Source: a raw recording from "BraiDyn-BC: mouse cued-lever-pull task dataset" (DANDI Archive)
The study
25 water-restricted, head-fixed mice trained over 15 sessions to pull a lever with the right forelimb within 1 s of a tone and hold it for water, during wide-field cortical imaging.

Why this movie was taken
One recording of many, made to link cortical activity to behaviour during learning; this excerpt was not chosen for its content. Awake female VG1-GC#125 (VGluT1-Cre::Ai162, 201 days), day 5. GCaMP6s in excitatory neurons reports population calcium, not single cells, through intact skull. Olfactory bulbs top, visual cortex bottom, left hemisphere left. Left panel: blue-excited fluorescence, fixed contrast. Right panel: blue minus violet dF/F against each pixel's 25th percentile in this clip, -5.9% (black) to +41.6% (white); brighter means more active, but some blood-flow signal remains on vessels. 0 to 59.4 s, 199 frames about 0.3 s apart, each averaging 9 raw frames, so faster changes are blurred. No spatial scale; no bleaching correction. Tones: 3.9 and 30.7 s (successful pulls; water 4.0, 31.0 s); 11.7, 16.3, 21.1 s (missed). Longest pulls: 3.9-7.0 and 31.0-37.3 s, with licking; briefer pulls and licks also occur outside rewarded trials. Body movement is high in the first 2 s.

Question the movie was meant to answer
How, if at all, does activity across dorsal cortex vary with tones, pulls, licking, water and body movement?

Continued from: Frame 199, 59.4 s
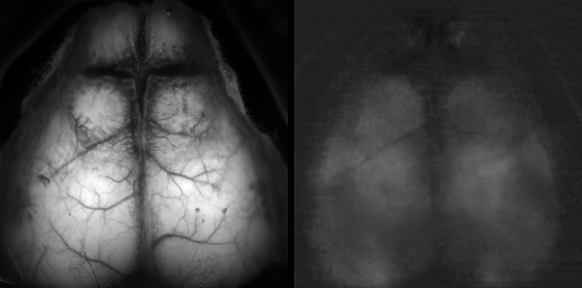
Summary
Excitatory neurons in motor, sensory, midline and visual cortex exchange signals with one another and with the thalamus, and GCaMP6s reports their pooled calcium. The network alternated between quiet and broad, largely bilateral bursts. Activity was raised during early movement (0.0 s), collapsed by 2.4 s, and spread from frontal cortex (4.5 s) to parietal and visual cortex during and after the first rewarded pull. Several cycles then ran from frontal-lateral cortex to paired parietal patches, probably limb or trunk somatosensory cortex, and visual cortex (9.9-11.4, 14.7-16.2, 22.8-24.0, 45.6-47.1 s). The strongest frontal bursts, near 40%, came at 30.9 s with the second rewarded pull and at 51.9 and 58.5 s with self-initiated pulls and licks, without tone or water. Frontal calcium then fell to about half or less within 0.6 s, near the decay rate of GCaMP6s, while parietal activity often persisted, including through the long hold to 36.9 s. At 59.4 s the last burst was still fading. The olfactory bulbs often rose as cortex declined. Residual in-plane brain motion was too small to explain the peaks.

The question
The movie answers much of it, by correlation. Frontal bursts followed action: 14 of 17 began within about half a second of a recorded pull or lick, against 5 or 6 expected by chance, although several brief pulls (such as 7.6, 39.7 and 52.8 s) brought no frontal burst. Licks alone sufficed at 9.9 and 14.7 s. Parietal activity instead tracked body movement, averaged over 2 s (correlation 0.81 here, 0.71-0.88 in three other recordings); visual cortex did so less strongly (0.65), and frontal cortex weakly (0.26). Tones alone had little visible effect: after the missed tones (11.7, 16.3, 21.1 s) no broad response appeared, only a small lateral frontal rise by 21.9 s that may be unrelated. Water was not needed for strong bursts, but around rewarded trials tone, pull, licking and water overlap too closely to separate. Recruitment was frontal mainly at onset, with parietal and far-lateral activity during the hold (33.0-36.9 s).

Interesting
1. The olfactory bulbs were often low at cortical onsets (14.7, 30.9, 51.6 s) and high as cortex declined (18.6, 43.2 s), trailing parietal activity by roughly 0.6-0.9 s, with exceptions (42.6, 52.5, 54.0 s). Changes in sniffing between movements could explain this. I am moderately sure of the pattern, but unsure of its cause. Respiration recording and violet-channel controls would test it.

2. The parietal phase was separable from frontal activation: it was absent around 29.4 s, when body movement was very low, and cut short by 51.0 s. Frontal cortex may mark discrete actions while parietal cortex follows how much the body moves. I am fairly sure of the dissociation. Video pose tracking, sensory mapping and silencing of motor or thalamic input would separate feedback from internal drive.

3. Parietal cortex and body movement were quiet before both rewarded tones (3.6, 30.6 s), but parietal cortex was active or fading around the missed ones. Stillness may favour detection, or the link may be chance: on day 11 the same mouse missed several tones while nearly still. My confidence is low with five tones. Pre-tone activity, pupil size and movement could be used to predict success across many trials and mice.

